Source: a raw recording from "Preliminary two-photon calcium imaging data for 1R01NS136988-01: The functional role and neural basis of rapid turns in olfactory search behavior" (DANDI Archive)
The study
GLNO neurons are putative members of the pathway carrying self-motion information through the paired noduli to the compass (EPG) neurons of the fly central complex, which track heading. The authors image left and right GLNO neurons in tethered flying Drosophila during mechanical or visual stimulation simulating rotation at different speeds, to ask how mechanosensation contributes to estimating self-rotation during rapid turns.

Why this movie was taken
It is one recording of many, from a visual yaw session in a 3-day-old female (sub-20; R76E11-Gal4 driving UAS-GCaMP7f and UAS-tdTomato). It was not chosen for what it shows and may be uneventful. The two noduli lie one above the other; which is the fly's left is not stated. Left panel: GCaMP7f, brighter with calcium. Right panel: tdTomato, an activity-independent reference, same field. The file's channel labels appear swapped; panels follow the caption. The excerpt lasts 59.67 s, 157 frames about 0.38 s apart, each averaging 6 raw frames, background-subtracted and smoothed, with fixed contrast set separately per panel. No motion or bleaching correction is stated. Stimulus times, wing movements and scale are not given.

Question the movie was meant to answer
Does GLNO calcium signal in each nodulus change during a visual yaw session in flight, and how do the two sides compare with each other and with the reference channel?

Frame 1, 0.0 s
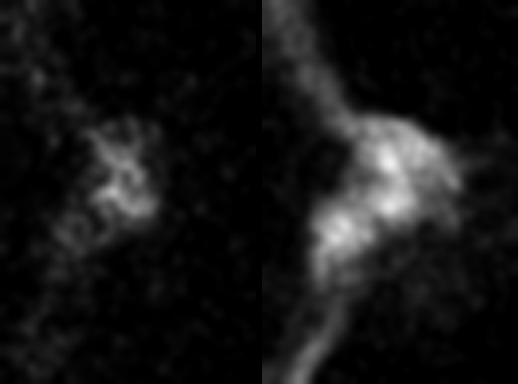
GLNO neurons are putative carriers of self-motion signals from the lateral brain into the paired midline noduli. In other work they contact PEN neurons there. PENs on the two sides shift the EPG heading bump in opposite directions around the ellipsoid body, so a difference between left and right noduli can act as a turn signal that updates the compass. A yaw session in flight asks whether visual rotation, without the mechanosensory input of real turning, drives GLNO terminals, and whether it does so with opposite sign on the two sides.

The tdTomato reference shows the anatomy: two neurite tracts run in from opposite sides and each expands into a dense arbor, the two lying side by side, presumably one per nodulus. The upper arbor is larger, with a curved outer rim, but the lower one contains patches nearly as bright.

At this moment GCaMP7f is clearly stronger in the upper nodulus, in a branched core, while the lower holds only a faint mesh and the tracts barely show. Because tdTomato differs less between the two arbors, calcium is probably higher in the upper terminals. Uneven GCaMP7f expression or focal depth could also contribute, and one frame cannot separate a standing bias from a response.

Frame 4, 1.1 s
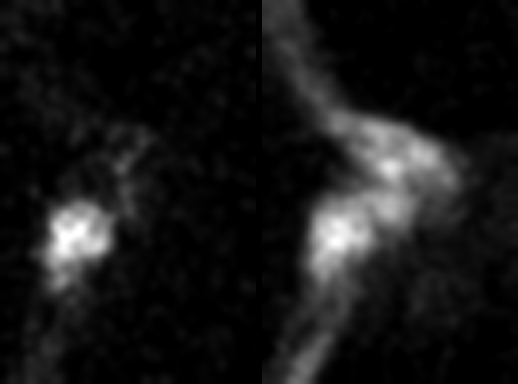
The two GLNO populations swap activity within about a second. Calcium in the upper nodulus falls first: its branched GCaMP7f core has dimmed by 0.4 s, while the lower nodulus is still faint. The lower terminals then brighten by 0.8 s and are intense at 1.1 s, leaving only thin traces in the upper arbor. This argues against a standing expression bias as the main cause of the initial asymmetry.

The tdTomato arbors stay in place with both tracts visible, so sideways movement is too small to produce the swap. The lower tdTomato arbor brightens by about a fifth while its GCaMP7f rises more than fourfold. GCaMP7f light leaking into the reference channel would do this without inflating the GCaMP7f change; a small focus change is the alternative.

Opposite changes are what a signed turn signal would produce, probably by exciting one side while withdrawing drive from or inhibiting the other. The upper decline may simply be calcium clearing after its input stopped. Without stimulus or wing records, visual motion cannot be distinguished from the fly's own attempted turn.

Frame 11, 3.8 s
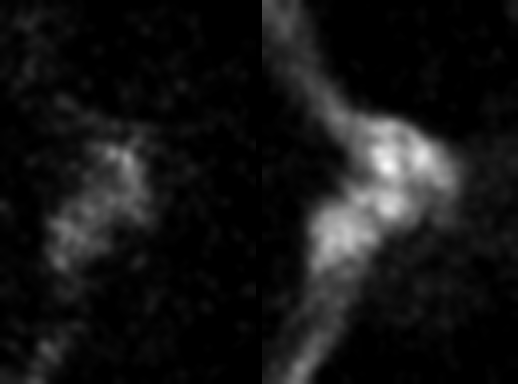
The lower GLNO terminals hold their calcium high for about two seconds, then lose it over less than a second. GCaMP7f stays intense there through 2.3 s, has shrunk to a smaller bright core by 3.1 s, is roughly halfway down at 3.4 s and weak at 3.8 s. The plateau probably reflects continued firing, because GCaMP7f typically decays within a second once input stops; the steep fall fits calcium clearing after that drive ended.

The upper nodulus stays weak throughout the plateau. Its branches brighten only at 3.8 s, after the lower side has fallen, leaving the two nearly balanced. That order fits input shifting back toward the upper side or release from inhibition, but a single dim frame cannot distinguish these.

In the tdTomato channel the lower arbor also dims by 3.8 s while patches in the upper arbor brighten, each following the GCaMP7f above it. This strengthens the case for GCaMP7f light leaking into the reference. The lower GCaMP7f loss is proportionally much larger, so a real calcium decline remains the better reading.

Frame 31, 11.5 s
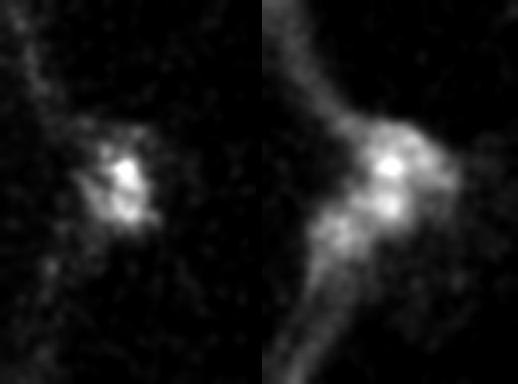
The GLNO system shifts back to the upper nodulus and mostly stays there, with one brief reversal. Upper terminals are strong by 4.2 s, so the near-balance at 3.8 s was probably a crossover. From 6.1 to 6.9 s the upper arbor is dim while the lower leads with a moderate GCaMP7f signal, and by 7.3 s the upper side leads again. It weakens from 9.6 s, and at 10.7 s both sides are weak and equal for a single frame before the upper terminals recover to strong calcium at 11.5 s.

The reversal at 6 s makes reciprocal, graded drive more likely than one side's calcium simply decaying, whereas the dip at 10.7 s shows that upper drive can fall to balance and resume without the lower side taking over. The lower episode is weaker and shorter than the first, so the balance may vary with turn strength or visual speed, though neither was recorded here.

The upper tract also becomes faintly visible in several upper-dominant moments, suggesting calcium rises along the neurites too. At 11.5 s two upper tdTomato patches brighten where GCaMP7f peaks, consistent with bleed-through or a focus shift. The outlines persist, so displacement alone cannot explain the swaps.

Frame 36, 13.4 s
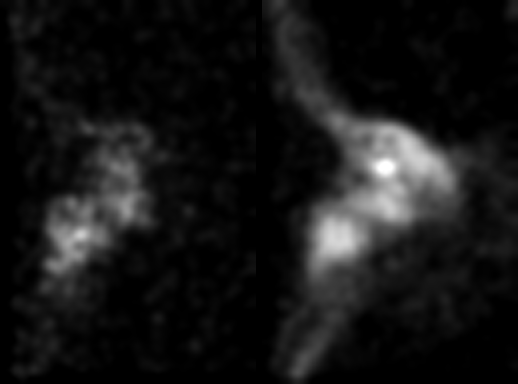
The GLNO system begins another handover from the upper to the lower nodulus. Upper terminals keep their calcium high through 12.6 s, although the brightest patches vary between frames, then fall by about a fifth at 13.0 s while the lower side is still faint. The lower arbor brightens within one further frame, so at 13.4 s it modestly leads while the upper branches still carry a signal.

The upper loss starts first, as in the first swap, but most of the exchange happens together: the upper side passes its half-way level and the lower side reaches its own within about the same frame. This fits one drive reversing sign quickly, with remaining upper signal that may be calcium still clearing. Coarse sampling cannot establish the delay between inputs.

tdTomato again brightens in the lower arbor as GCaMP7f rises, as bleed-through would produce. However, the compact upper tdTomato spot stays bright after GCaMP7f fades, so bleed-through cannot fully explain that spot; it probably includes a real local accumulation of tdTomato.

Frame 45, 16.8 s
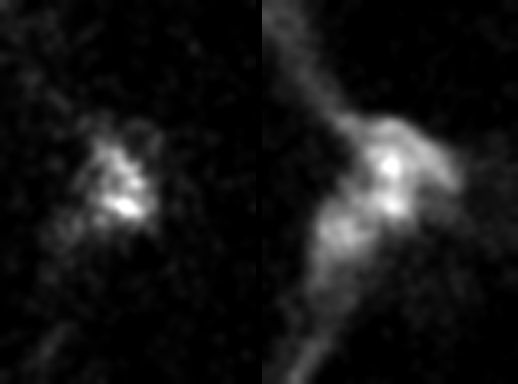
The GLNO system completes the handover to the lower nodulus, then swings back to the upper one through a moment when neither side is strongly active. Lower terminals build to a strong GCaMP7f signal by 14.5 s, hold much of it at 15.3 s and fade over the next two frames. At 16.1 s both arbors are faint, yet tdTomato still shows both clearly, so calcium has probably fallen on both sides. The upper terminals are intense by 16.8 s.

This low point supports drive leaving one side before the other is recruited, as expected if each side responds mainly to one turn direction. Strong lower activity lasts about two seconds, as in the first episode, perhaps reflecting a repeated stimulus. The lower tract also shows faint GCaMP7f during this episode, matching the upper tract's earlier behaviour.

The compact upper tdTomato spot dims, then rebrightens at 16.1 s before upper GCaMP7f becomes strong, pointing to slight movement or focus change as well as any bleed-through.

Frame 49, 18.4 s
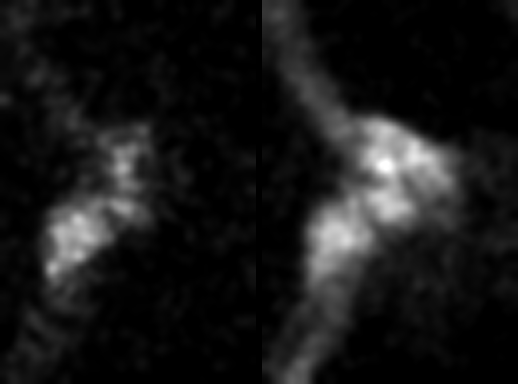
The GLNO system holds calcium high in the upper nodulus for a little over a second, then hands activity to the lower one almost at once. Upper terminals stay intense through 17.6 s and have dimmed only partly by 18.0 s, with the lower side still a faint mesh. By 18.4 s the lower arbor clearly leads, while the upper branches and the part of the arbor nearest the lower nodulus keep a weaker signal.

Unlike the 16.1 s swing, this one shows no moment with both sides quiet. A silent gap is therefore not a fixed feature of the handover; a faster reversal of drive could recruit the lower side before upper calcium clears, and averaging within each frame could add to the overlap.

The lower tdTomato arbor is unchanged at 18.0 s and brightens only with its GCaMP7f at 18.4 s, as bleed-through would produce, so a focus shift need not be invoked. The compact upper tdTomato spot stays bright as upper GCaMP7f falls, supporting a real calcium decline there.

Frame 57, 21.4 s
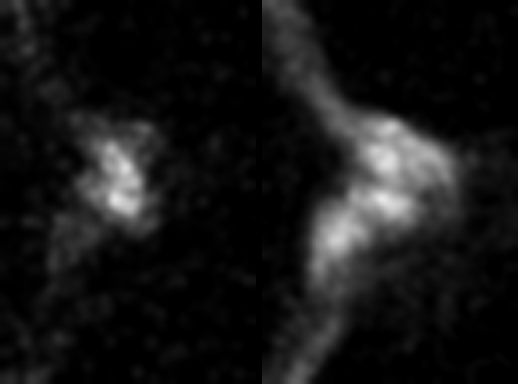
The GLNO system returns activity to the upper nodulus, this time with a hesitation. Calcium in the lower terminals peaks at 18.7 s, has partly fallen by 19.5 s and is weak by 19.9 s, when the upper terminals already lead slightly. The upper GCaMP7f then hovers at a moderate level, sagging at 20.7 s, before stepping up at 21.0 s to a strong signal at 21.4 s, with a faint lower mesh remaining.

GCaMP7f typically rises well within one of these frames, so the second-long hesitation probably reflects weak or wavering drive rather than sensor lag. The hemibrain connectome contains only four GLNO cells in all [PMC9477501], so graded firing in one or two cells per side is likelier than progressive recruitment of many. Strong lower activity lasted only about a second, but it follows a longer lower episode by about five seconds, just as the weak episode near 6.5 s followed the first one. The long-then-short pair has therefore recurred after roughly 12 s, as a repeating stimulus could produce; two repeats are not proof.

The lower tdTomato arbor dims after 18.7 s as its GCaMP7f falls, in line with bleed-through.

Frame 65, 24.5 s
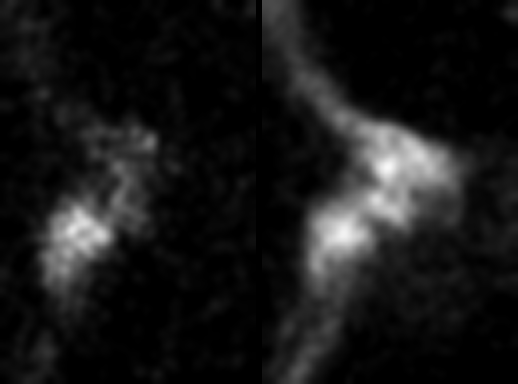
The GLNO system keeps the upper nodulus in the lead for most of this interval, at an uneven level, then switches to the lower one within a single frame. Upper GCaMP7f dips at 21.8 s, recovers at 22.2 s, settles somewhat lower from 22.6 to 23.3 s with two compact bright patches at 23.0 s, and is strongest at 23.7 s before falling at 24.1 s. The upper tdTomato arbor stays bright through these dips, so drive to these terminals probably fluctuates, though small focus changes could shift which patches stand out.

The lower terminals hold only a weak mesh, slightly stronger by 24.1 s, and are clearly dominant at 24.5 s while the upper branches keep a dim residue. After the hesitant return to the upper side around 20 s, this abrupt handover suggests that the reversal rate follows the input rather than a fixed circuit rhythm.

The lower tdTomato arbor also brightens at 24.5 s by about a fifth. Bleed-through of GCaMP7f into the reference would do this, and the much larger GCaMP7f change is probably real calcium.

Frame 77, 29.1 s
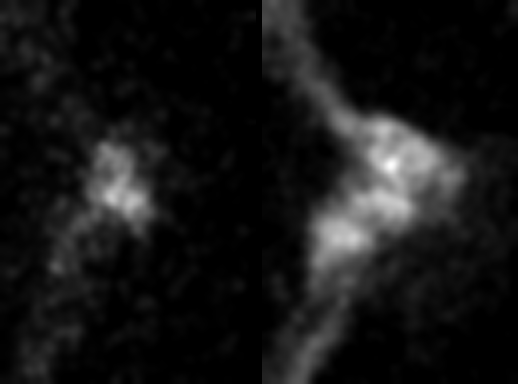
The GLNO system holds the lower nodulus active for about three and a half seconds, its longest lower episode so far, then passes through a low point and returns to the upper side. Lower GCaMP7f is strong from 24.5 s, sags by about a third at 25.6 s without an upper gain, is brightest at 26.8 s, falls to a weak mesh by 28.3 s, and remains weak at 29.1 s. Such a long episode suggests continued drive, since the sensor alone would decay sooner, and the lower tract also shows signal. Upper branches fade further during the plateau, so their residue at 24.5 s was probably calcium still clearing or weak drive being withdrawn.

Both sides are dim at 28.3 s and equal at 28.7 s before the upper terminals recover by 29.1 s, mainly in the core rather than along the outer rim. This repeats the quiet crossover of 16.1 s. Lower tdTomato stays bright at 28.3 s while GCaMP7f has dropped, so displacement cannot readily explain the loss. Lower episodes range from about one to four seconds, but the longer ones begin near 1, 13 and 24.5 s, roughly 12 s apart, so a repeating stimulus with variable responses remains possible.

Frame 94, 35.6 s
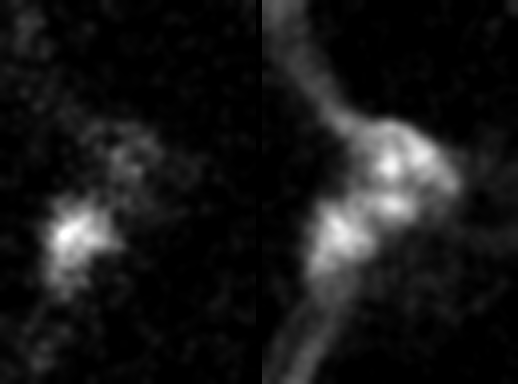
The GLNO system keeps favouring the upper nodulus for nearly six seconds, apart from a brief collapse, and then hands activity to the lower one. Upper calcium is strong by 29.8 s and falls sharply at 31.4 s, and by 31.7 s both arbors carry only a similar weak GCaMP7f mesh, while both tdTomato arbors remain clear. The upper terminals, not the lower ones, then recover by 32.1 s and peak at 33.3 s, when the lower side is barely visible. A balanced low state therefore need not lead to a reversal: turn-related drive may have fallen toward zero and resumed in the same direction, though a very brief lower response could have been missed. The collapse falls about 12 s after the short lower episode at 18.7 s, where a recurring pattern would have placed another one.

The upper tract and the fringe near its entry also show signal around the peak, suggesting calcium rises along the neurites. Upper calcium has declined by 34.4 s, before the lower side is strong at 35.6 s. Upper tdTomato remains bright then, including along the rim, so lost focus cannot readily explain the upper GCaMP7f fall; the lower tdTomato gain at 35.6 s is of the size bleed-through would give.

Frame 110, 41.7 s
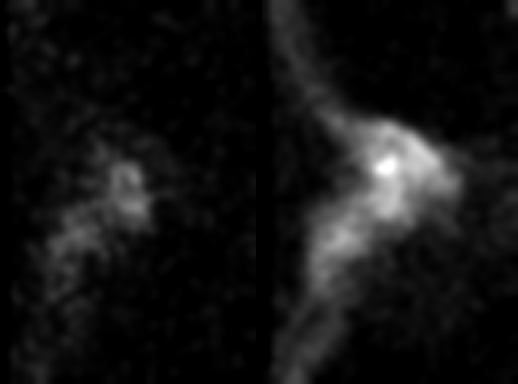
The GLNO system keeps the lower nodulus dominant for about five seconds, apart from a dip, then approaches balance. Lower terminals hold strong calcium through 37.5 s while the remaining upper GCaMP7f fades. At 38.6 s the lower signal has dropped to a weak patch with no matching upper gain, and by 39.8 s it is intense again. This mirrors the upper side's collapse and recovery around 31.4 s, so either side can apparently lose much of its drive and regain it without a reversal. A turn signal whose size falls while its direction stays the same would do this. Lower tdTomato dims only modestly at the dip, so focus change alone is unlikely to explain it.

Lower calcium is moderate at 40.5 s and weak by 41.7 s, when the upper core slightly leads and the outer rim stays quiet. This resembles earlier crossovers, but lower tdTomato also dims and the compact upper spot brightens, so movement may exaggerate the shift.

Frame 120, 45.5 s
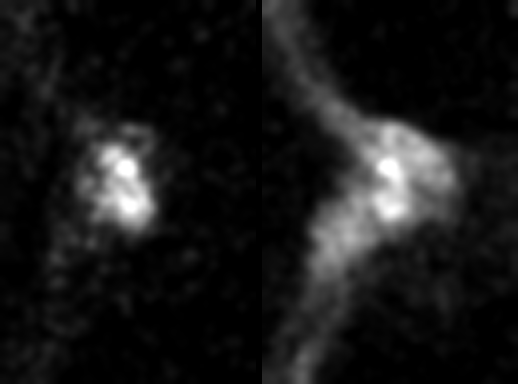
The GLNO system completes the crossover to the upper nodulus, reverses briefly and weakly, then returns. Upper terminals carry strong calcium by 42.1 s, so the slight lead at 41.7 s was probably a real shift in drive rather than movement alone. Their GCaMP7f falls in steps from 42.8 through 43.6 s, and at 44.0 and 44.4 s the lower terminals lead with only a moderate signal. At 44.8 s both sides are partly active, and by 45.5 s the upper core is intense and the lower side faint.

This small reversal resembles the one near 6.5 s and fits a graded turn signal that barely crosses zero before swinging back. It also follows the long lower episode before it by several seconds, as the short episodes near 6.5 and 18.7 s followed theirs. The overlap may be lower calcium still clearing as upper drive resumes.

Lower tdTomato rises by about a fifth from 42.8 to 44.4 s while lower GCaMP7f triples, mostly as bleed-through would predict, so the lower gain is probably real calcium. At 45.5 s the tdTomato-bright outer rim again carries little GCaMP7f, perhaps because it contains neurites that are less active or express less sensor.

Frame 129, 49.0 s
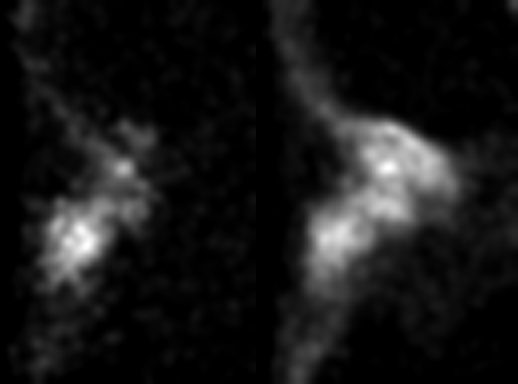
The GLNO system lets the upper nodulus wind down over about two seconds, then passes to the lower one through a moment when both sides are active. Upper terminals stay intense through 46.3 s, weaken by 46.7 s and are dim by 47.4 s; a partial recovery at 47.8 s sags at 48.2 s. At 48.6 s the upper GCaMP7f surges again to nearly its earlier level while the lower side rises at the same time, and by 49.0 s the lower terminals are intense and the upper falling.

This is the clearest overlap so far, and it goes against drive always leaving one side before the other is recruited. The two sides can probably be driven together for a moment; alternatively a rapid upper-to-lower reversal within one averaged frame could look like overlap.

The lower tdTomato arbor is little changed at 48.6 s as its GCaMP7f doubles, so that gain is probably real calcium. The compact upper tdTomato spot dims at 47.4 s, so a focus shift may slightly deepen that dip.

The upper tract remains faintly visible at 49.0 s, while the upper terminals still hold about half of their recent signal, so tract and terminals are probably declining together.

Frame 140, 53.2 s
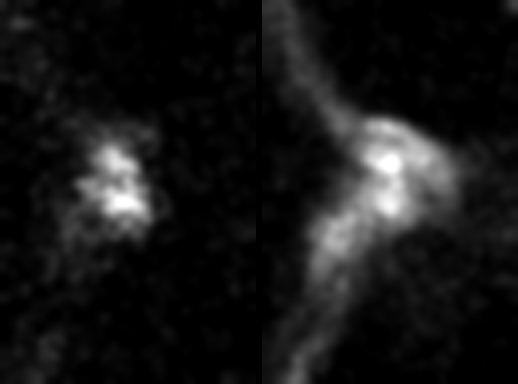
The GLNO system keeps the lower nodulus dominant for about three seconds at a flickering level, then swings to the upper one through a weak state. Lower calcium sags at 49.7 s, recovers at 50.1 s, sags more mildly at 50.5 s and is strong again at 50.9 and 51.3 s, before tapering to weak by 52.4 s. The upper branches only fade or stay faint during these sags, so lower drive probably weakened and resumed twice without reversing, milder versions of the dip at 38.6 s.

The upper terminals go from a dim mesh at 52.4 s to a modest lead at 52.8 s and intense GCaMP7f at 53.2 s, again in the core and hardly along the rim. The lower side has already fallen before this gain. Lower tdTomato is slightly dim at 52.4 s, so a focus shift may add a few per cent to the lower loss, but GCaMP7f has roughly halved from its plateau. At 53.2 s two upper tdTomato spots brighten where GCaMP7f peaks, as bleed-through would produce.

The upper tract is only faintly visible despite intense upper terminals, so tract signal in a single frame is a noisy guide to activity on that side.

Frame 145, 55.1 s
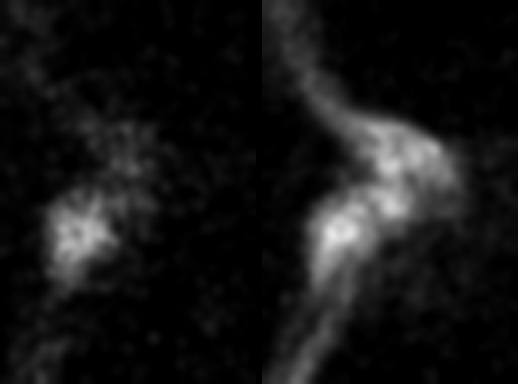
The GLNO system winds down the upper nodulus over about a second, then recruits the lower one within a single frame. Upper calcium is strong through 53.6 s, declines in steps from 53.9 s and is dim by 54.7 s, when the lower terminals still show only a faint mesh. By 55.1 s the lower arbor clearly leads with moderately strong GCaMP7f. Loss again precedes gain, fitting a graded turn signal that tapers toward zero before changing sign.

The upper arbor does not fade evenly: the patch farther from the lower nodulus weakens first, while the one nearest it is still bright at 53.9 s and remains the last focus at 54.7 s. Different GLNO branches may therefore lose drive, or clear calcium, at different rates.

The two upper tdTomato spots also dim, partly as bleed-through fades, though a small focus shift may exaggerate the upper decline slightly. Lower tdTomato gains about a fifth at 55.1 s while lower GCaMP7f more than doubles, so the lower gain is probably mostly real calcium.

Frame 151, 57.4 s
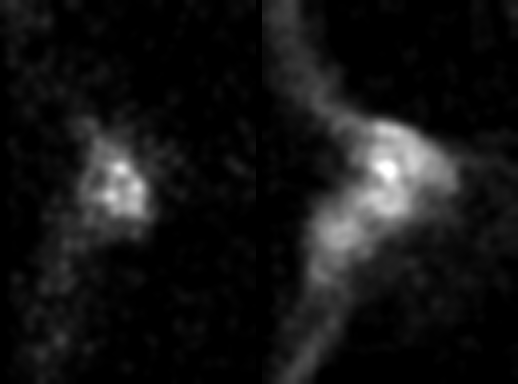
The GLNO system holds the lower nodulus active for about a second and a half, lets it wind down, and swings to the upper one through another low point. Lower GCaMP7f strengthens through 55.8 s and is still strong at 56.2 s. At 56.6 s it has shrunk to a core as the part nearest its tract fades first, so uneven loss across branches is not peculiar to the upper arbor. At 57.0 s both sides carry only a similar weak mesh, and one frame later the upper core is intense while its rim stays quiet. Slow loss followed by abrupt gain again fits drive tapering toward zero before changing sign, though calcium clearing adds to the taper.

Both tdTomato arbors remain clear at 57.0 s, so the shared low is probably real calcium loss. At 57.4 s the compact upper tdTomato spot brightens and the lower arbor dims by several per cent more than bleed-through would give, so a small focus shift may accompany the final swing; upper GCaMP7f nearly triples, far more than focus is likely to explain.

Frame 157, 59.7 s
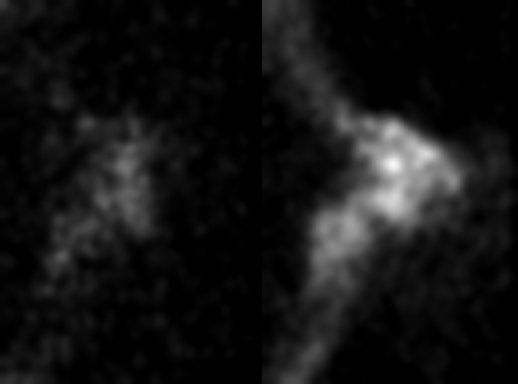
The GLNO system starts to shift toward the lower nodulus but does not complete the reversal, and the excerpt ends with both sides low. Upper calcium peaks in two compact patches at 57.8 s and then weakens as the lower terminals brighten; at 58.5 and 58.9 s both arbors carry moderate GCaMP7f. The lower signal then fades by 59.3 s while the upper core persists, and by 59.7 s both hold only a dim mesh, the upper still slightly stronger. Because upper calcium is sustained through this overlap, clearing alone is unlikely to explain it. As at 48.6 s, both sides can probably be driven together, so my picture of loss preceding gain is common but not a rule; small, fast reversals blurred by frame averaging are an alternative.

Lower tdTomato brightens slightly at 58.5 s, about as much as bleed-through predicts, and both arbors remain clear at 59.7 s, supporting a real shared calcium fall. Across the minute the two sides mostly alternate far more than tdTomato changes. Longer lower episodes have returned about every 12 s, which suggests a repeating input, but without stimulus times this cannot be assigned to visual yaw.

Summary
GLNO neurons are thought to carry self-motion signals to the noduli, where a left-right imbalance could update the EPG compass. Here GLNO calcium alternates between the two noduli throughout the minute (correlation about -0.74), changing roughly four- to fivefold on each side. The upper side leads at 0 s and the lower by 1.1 s; nine lower-led episodes occur in all, separated by upper ones. Their order is not random: long lower episodes centre near 2, 15, 26, 38 and 51 s, and short ones near 6.5, 19, 44 and 56 s, with only an upper collapse at 31.7 s where another short one would fall. The pattern therefore recurs about every 12.5 s, though episode lengths vary from under one second to about six. Handovers can be nearly immediate (18.4 s), hesitant (around 20 s), overlapping (48.6 s) or pass through a shared low (16.1, 28.7, 57.0 s). Calcium also collapses and recovers on the same side (31.7, 38.6 s). A graded, signed turn signal following a repeating input would probably produce most of this.

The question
Partly answered. GLNO calcium clearly changes in each nodulus, and the two sides mostly change in opposite directions: compare upper dominance at 0.0 and 29.1 s with lower dominance at 1.1 and 49.3 s. Both tdTomato arbors stay in place. Their brightness varies by only about 7-11% and largely follows the local GCaMP7f in a fixed proportion, as green light leaking into the reference would; such leak cannot inflate the GCaMP7f changes. Small focus shifts of a few per cent remain possible. Lower tdTomato also stays bright while its GCaMP7f is weak at 28.3 and 48.2 s. Opposition is incomplete at 48.6 and 58.5 s, when both are active, and at 31.7 and 59.7 s, when both are low. Recurrence near 12.5 s also appears in four other flies' visual yaw recordings, with similar timing within the session, but not in one fly given mechanosensory stimulation. That points to a shared, stimulus-linked drive, whether GLNO cells respond to visual motion directly or through attempted turns. Without stimulus times or wing records this is an inference, and neither nodulus can be assigned a turn direction.

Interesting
1. The roughly 12.5 s recurrence of a long and then a short lower episode suggests that GLNO cells follow a repeating yaw sequence, with variable added changes from the fly or circuit. Confidence is moderate: five cycles, no stimulus record. Aligning calcium to recorded pattern position and wing strokes would separate visual drive from steering.

2. Handovers are lopsided in this fly. Lower activity usually falls half a second or more before upper activity rises (16.4, 28.7, 41.7 s), whereas upper-to-lower swaps are nearly simultaneous (13.4, 24.5 s) or overlap (48.6 s). Unequal thresholds on the two sides or the shape of the input could cause this. Confidence is low, since it was not clear in other flies. Faster imaging with symmetric yaw steps, and silencing one side, would test it.

3. Activity sometimes drops and returns without reversing (31.7, 38.6, 49.7 s). Signal size may therefore vary separately from direction, as graded turn speed would require. Confidence is moderate; a brief opposite response could be missed. Stepped yaw speeds with wing-stroke recording would test this.

4. The upper outer rim is bright in tdTomato but carries little GCaMP7f even when the core is active (29.1, 45.5, 57.4 s). It may hold less active GLNO branches, other neurites labelled by the driver, or less sensor. Confidence is low to moderate. Single-cell labelling, volumetric imaging and strong depolarisation would separate these.

